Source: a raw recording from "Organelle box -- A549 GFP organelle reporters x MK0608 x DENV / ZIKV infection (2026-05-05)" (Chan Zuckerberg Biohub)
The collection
Live human A549 lung adenocarcinoma cells carry one GFP organelle marker and one mCherry virus reporter, with or without dengue (DENV) or Zika virus, and with MK-0608, an inhibitor of viral genome replication, or its solvent DMSO. Each field was imaged in 3D every 6 h by spinning-disk confocal.

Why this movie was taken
It is one of 16 fields of the uninfected, DMSO-treated control for this marker; fields may overlap and are not independent replicates. Top left: GFP-SEC61B, endoplasmic reticulum (archive maximum projection, perhaps not the cells' whole depth). Top right: label-free phase, one plane. Bottom left: mCherry pAL40, a DENV infection sensor; from general knowledge, not the record, such sensors are anchored in the endoplasmic reticulum and enter the nucleus when cut by viral protease. Bottom right: merge, GFP green, mCherry magenta. Four frames at 0, 6, 12 and 18 h after the first; 0.353 µm per pixel. Fluorescence is reduced in size, with gamma 0.7 and fixed contrast; the brightest parts can saturate. Bleaching, drift and focus are uncorrected. Cells can move, divide or detach unseen between frames.

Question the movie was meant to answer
Without virus or antiviral, what do the cells, the SEC61B signal and the sensor's location look like over 18 h, and does anything change?

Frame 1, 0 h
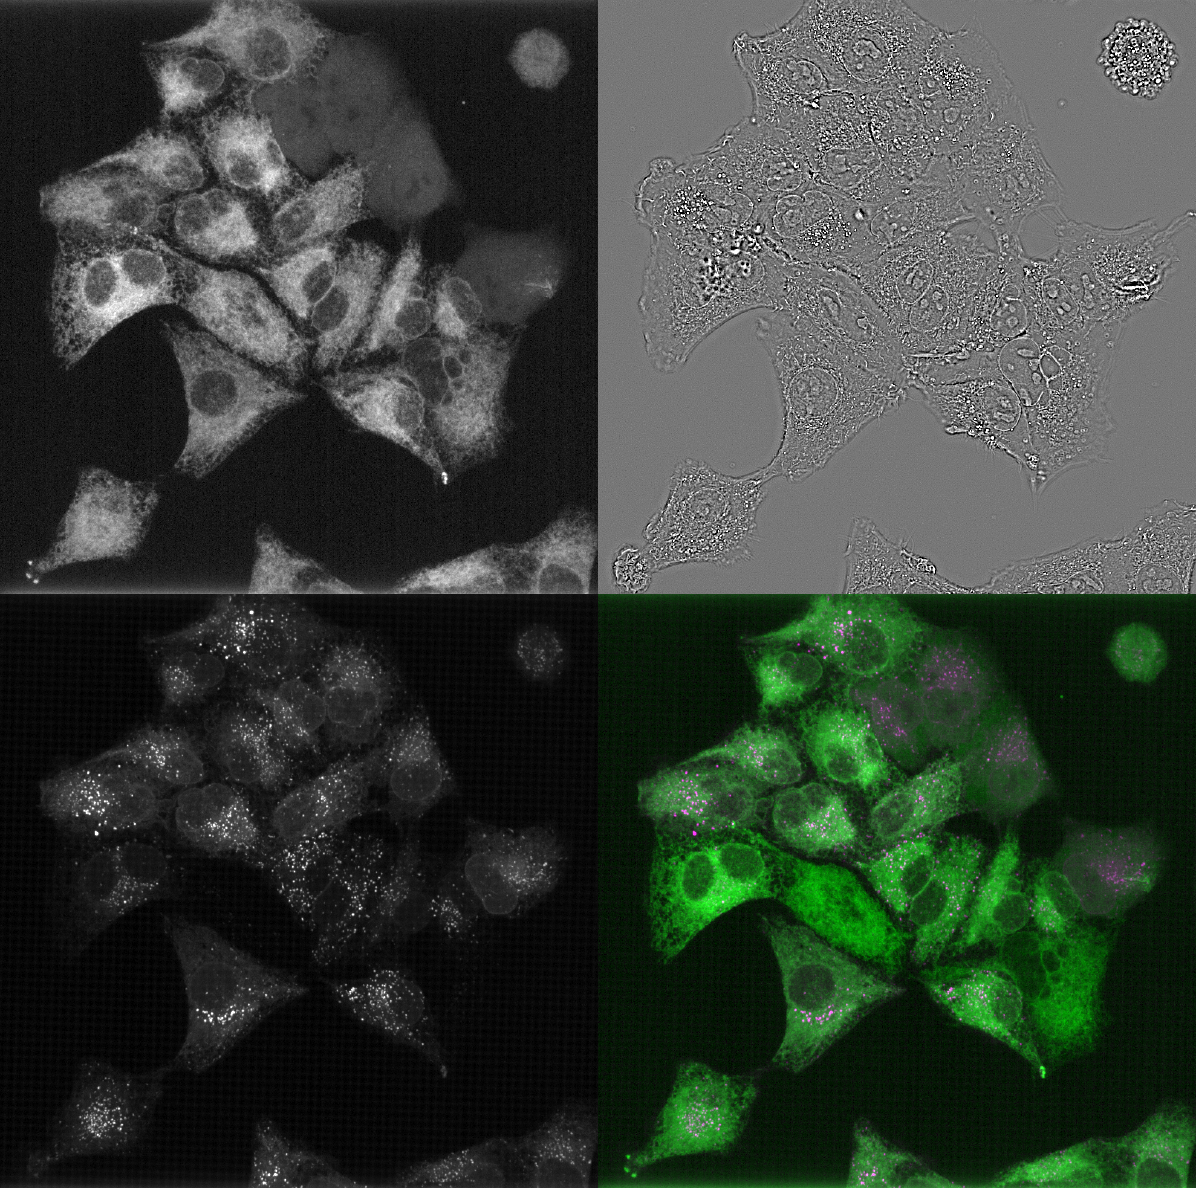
These A549 cells, a flattened lung adenocarcinoma line, are growing as an attached island with no virus and no inhibitor. SEC61B is a subunit of the ER translocon, through which new secretory and membrane proteins enter the ER, so its GFP tag outlines the nuclear envelope, the dense perinuclear ER and a looser network toward the cell edges. Flaviviruses remodel this membrane to replicate, and their protease should cut the sensor and send mCherry into the nucleus, as shown for a similar ER-anchored reporter [PMC9640912]. This control tests whether either marker changes without infection.

At the start the ER looks ordinary, and the sensor appears uncut: it faintly rims many nuclei. Their interiors are not empty of mCherry but are mostly no brighter than the diffuse cytoplasm, probably because ER above and below the nucleus is projected onto it. The brightest sensor signal sits in puncta, clustered beside the nucleus in many cells and scattered in others. They are probably lysosomes, where mCherry stays fluorescent [PMC3931630], though aggregates are possible; they cannot reflect viral cleavage here.

Expression is uneven. Four cells on one flank carry the sensor but have only weak GFP, which fills nucleus and cytoplasm alike without outlining ER, so they may lack tagged SEC61B altogether. An elongated cell in the island has strong SEC61B and almost no sensor. One cell has two nuclei and another a large nucleus beside several small ones, suggesting earlier division errors, common in cancer lines. A lone rounded, granular cell may be dying or poorly attached; one frame cannot tell.

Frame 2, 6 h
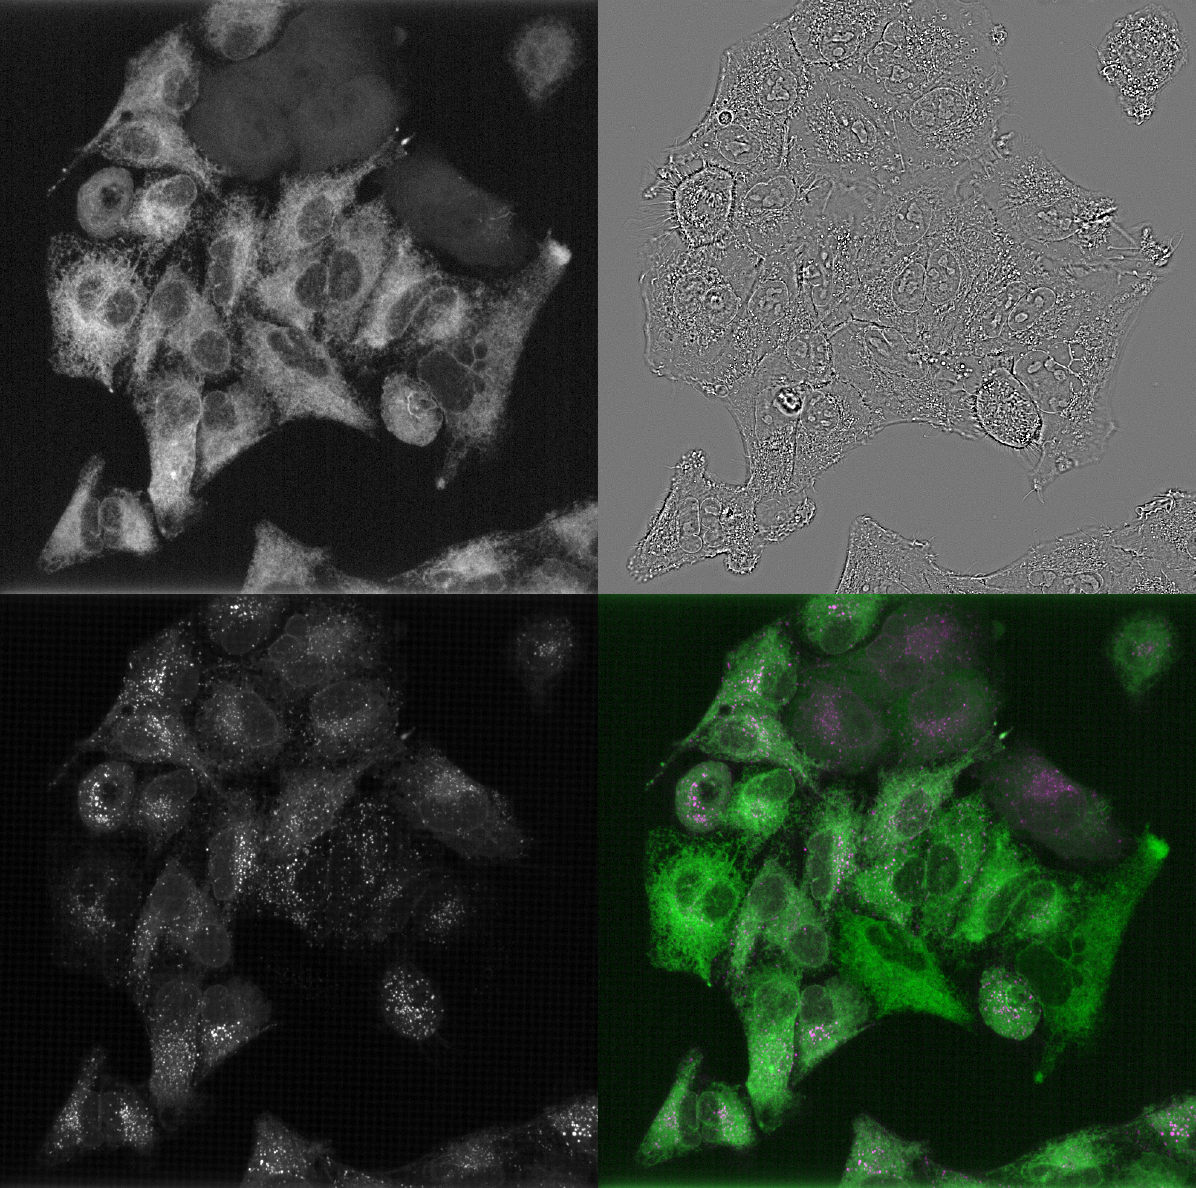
The uninfected cells keep crawling and probably dividing, and nothing suggests sensor cleavage: mCherry still rims interphase nuclei whose interiors are no brighter than at 0 h, and it still fills puncta. Two cells have rounded up while staying tethered by retraction fibres, probably to divide. In one, SEC61B and the diffuse sensor both form a ring around a cleared centre, as expected when mitotic ER is excluded from the spindle region [PMC13337110]; in the other, bright ER folds remain near the middle and sensor puncta are scattered, perhaps an earlier stage. Without a DNA marker, neither stage is certain. At the outlying cell's site, two cells with facing nuclei and similar puncta are probably its daughters.

The lone rounded cell now shows a nucleus and has pushed out a blebbing protrusion, so it looks more like a living, poorly spread cell than a dying one. The two-nucleus and multi-nucleus cells persist, the latter drawn out into a long ER-filled extension. The four weak-GFP cells and the sensor-poor cells kept their expression levels, suggesting stable differences between cells.

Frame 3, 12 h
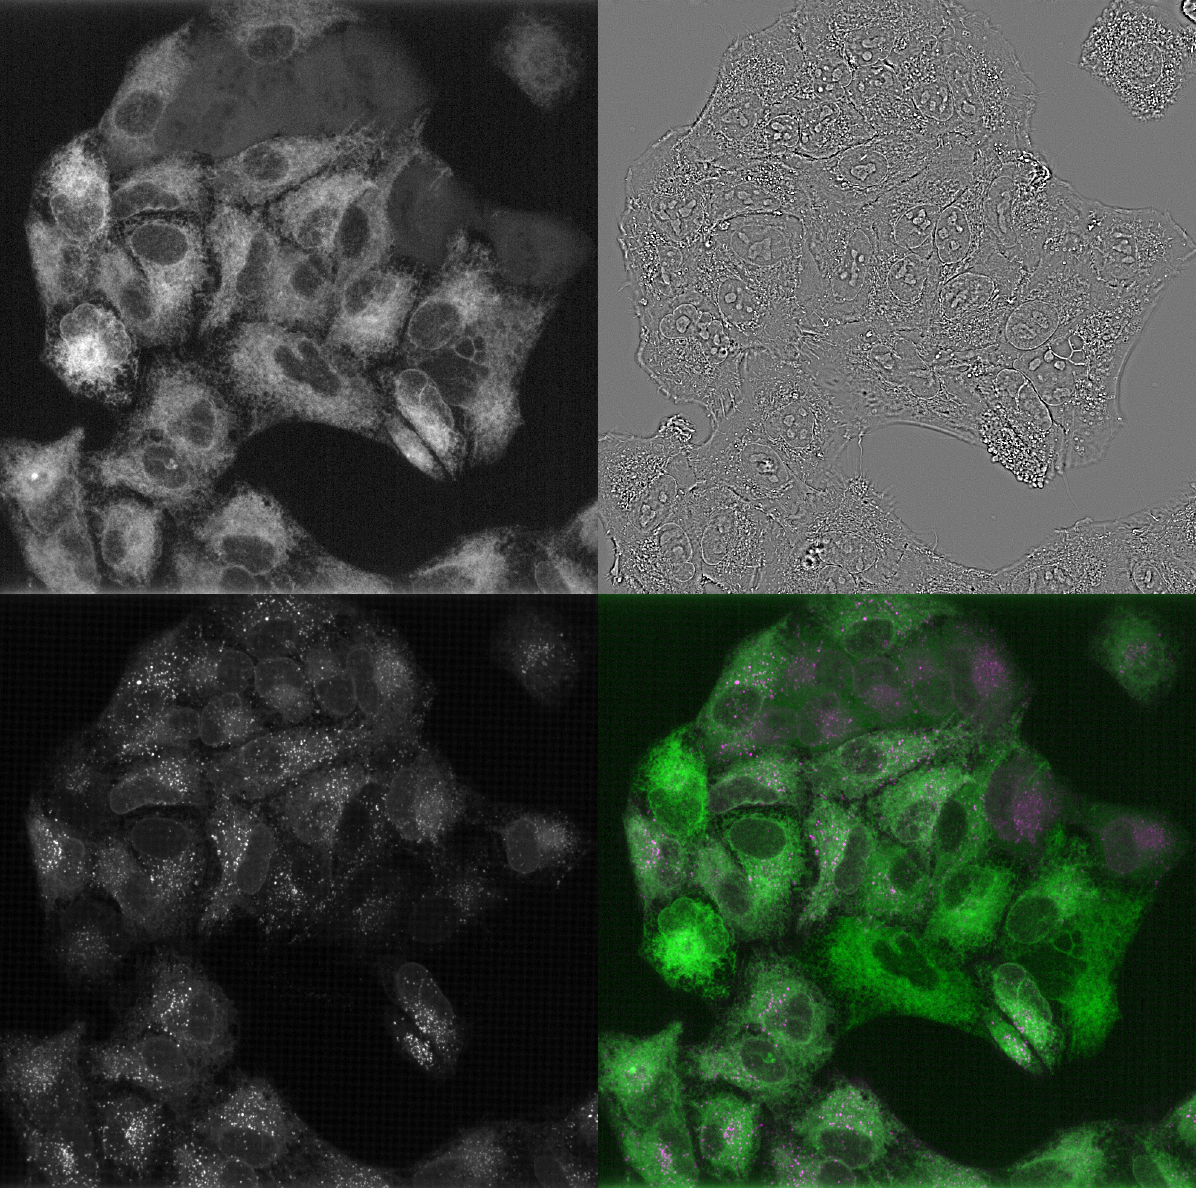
The uninfected population is probably completing divisions and is filling space, still with no sign of sensor cleavage: mCherry rims many interphase nuclei and stays in puncta, with no nucleus clearly filling. The clearest change is in the weak-GFP group, which held four cells at 6 h and now holds about eight nuclei, smaller than before. All have the same weak GFP and clear sensor, and the one cell at the island's edge has become two. Near-synchronous division with inheritance of the expression pattern fits best, although a cell could have entered unseen from outside the field.

Where the rounded cell with bright ER folds stood, two nuclei now meet along a straight shared boundary and the cytoplasm below is split into two slender strips with similar puncta. It probably divided and its daughters are still pressed together, though incomplete separation is possible. The other rounded cell is gone too, but crowding hides its daughters.

The two-nucleus cell is no longer recognisable. Two cells with strong SEC61B and little sensor now flank its site, one with a large lobed nucleus, so it may have divided, though separation by migration is possible. The multi-nucleus cell persists but has retracted its long extension. The lone cell has flattened into a polygon, confirming it was alive. Migration has joined the island to its neighbours.

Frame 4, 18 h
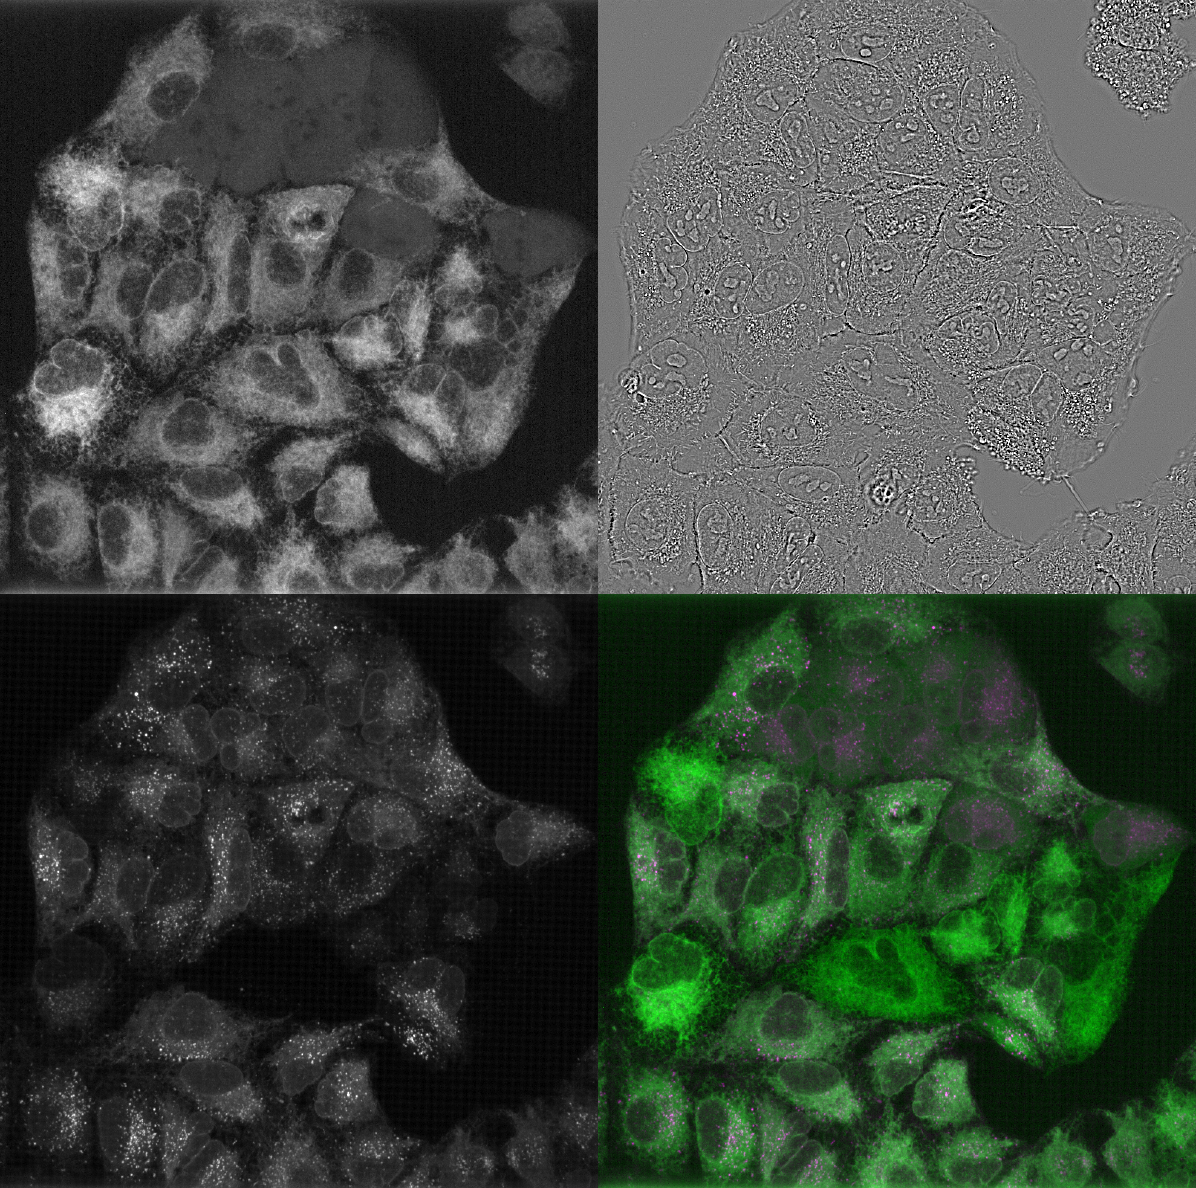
The uninfected culture keeps closing its gaps and probably dividing, and the sensor still gives no sign of cleavage. mCherry rims nuclei and fills puncta. The faint haze over weak-GFP nuclei has been there since 0 h at about the level of the diffuse cytoplasm and has not built up; it probably comes from projected ER above or below. The brightest puncta are about a fifth dimmer than at 0 h while diffuse sensor has not fallen, so uniform bleaching alone does not explain it; crowding, dilution by growth or turnover are possible.

The lone cell is now two abutting cells, so it most likely divided. Where two strong-SEC61B, sensor-poor cells stood beside the multi-nucleus cell, four small ones now sit with dense ER beside their nuclei. Two unseen divisions fit best, with expression level inherited. The weak-GFP nuclei still number about eight. The multi-nucleus cell, which has again sent an ER-filled extension along the free edge, and the neighbour with the deeply cleft nucleus persist undivided.

One cell has bright ER around small clearings that also lack sensor, and no clear nucleus, perhaps mitosis or a vacuole. Weak-GFP cells stay weak, and one has been separated from the free edge by a SEC61B-positive cell, showing continued migration.

Over 18 h, proliferation and movement change the picture, while ER organisation and the sensor's absence from nuclear accumulation stay broadly stable.

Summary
Uninfected A549 cells spread, moved and probably divided for 18 h without visible disruption of the ER. SEC61B, a translocon subunit, marked the nuclear envelope, dense perinuclear ER and peripheral network. The sensor, presumably ER-anchored, faintly rimmed nuclei, while its brightest signal stayed in puncta, often juxtanuclear. At 0 h the cells formed a loose island. By 6 h two had rounded up, one with SEC61B ringing a cleared centre, as expected in mitosis, and an outlying cell had probably become two. By 12 h the weak-GFP group had gone from four cells to about eight nuclei, two facing nuclei and paired slender strips of cytoplasm occupied one rounded cell's site, and the island had joined its neighbours. The lone rounded cell blebbed at 6 h, flattened by 12 h and was probably two cells by 18 h, when four small cells also stood where two had been beside the multi-nucleus cell. Six-hour gaps hid the divisions themselves, so these lineages are inferred. Cells covered a little over half of the field at 0 h and about four fifths at 18 h, through migration and probably proliferation.

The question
Partly answered. All four frames show the sensor as a nuclear rim, diffuse cytoplasmic signal and puncta. Nuclear interiors carry a haze from 0 h onward, mostly no brighter than the diffuse cytoplasm and without a consistent rise in the nuclei sampled, so this field shows no visible sign of cleavage without virus. The puncta did change: the brightest dimmed by about a fifth and their share of sensor signal fell from about 19% to 13%, with the same trend in two other fields of this well and one uninfected MK-0608 field. Since diffuse signal did not fall, uniform bleaching alone does not explain this. SEC61B keeps its reticular and nuclear-envelope pattern; local changes accompany rounding (6 h), respreading and crowding, and dense ER patches occur from 0 h onward with no overall rise in brightness. What changes most is cell number, shape and position. Small nuclear increases cannot be excluded, because the images are projected, gamma-adjusted and uncorrected for bleaching. Uninfected fields alone, without an infected comparison, cannot show that the sensor works, and one hand-checked field gives no reliable false-positive rate.

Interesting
1. SEC61B and sensor levels vary separately: some cells have weak GFP but clear sensor, others the reverse, and probable daughters keep the pattern. The weak GFP fills nucleus and cytoplasm without outlining ER, so these cells may lack tagged SEC61B and show only autofluorescence or free GFP; different insertions or stable silencing are also possible. They cannot report ER changes, and sensor-poor cells might be missed as infected. Confidence is high for the variation, moderate for inheritance. Sort the classes, follow them over generations, compare with untagged cells and measure transgene copies and transcripts.

2. The multi-nucleus cell and a neighbour with an increasingly cleft nucleus persist without visible division, while smaller cells appear nearby and the weak-GFP group doubles its nuclei. Earlier missegregation or failed cytokinesis may have slowed their cycle. Persistence is fairly certain; arrest is a guess, since 18 h may be shorter than one cycle. Image a DNA marker and a cell-cycle reporter for several days, then stain p53 and p21.

3. Sensor puncta persist without virus and lack matching SEC61B spots, suggesting lysosomal turnover or aggregation; mCherry is known to stay fluorescent in lysosomes [PMC3931630]. I am sure of the puncta and their slow dimming, unsure of their identity. Co-stain LAMP1 and test lysosomal protease inhibitors; immunoblotting would show whether free mCherry accumulates.

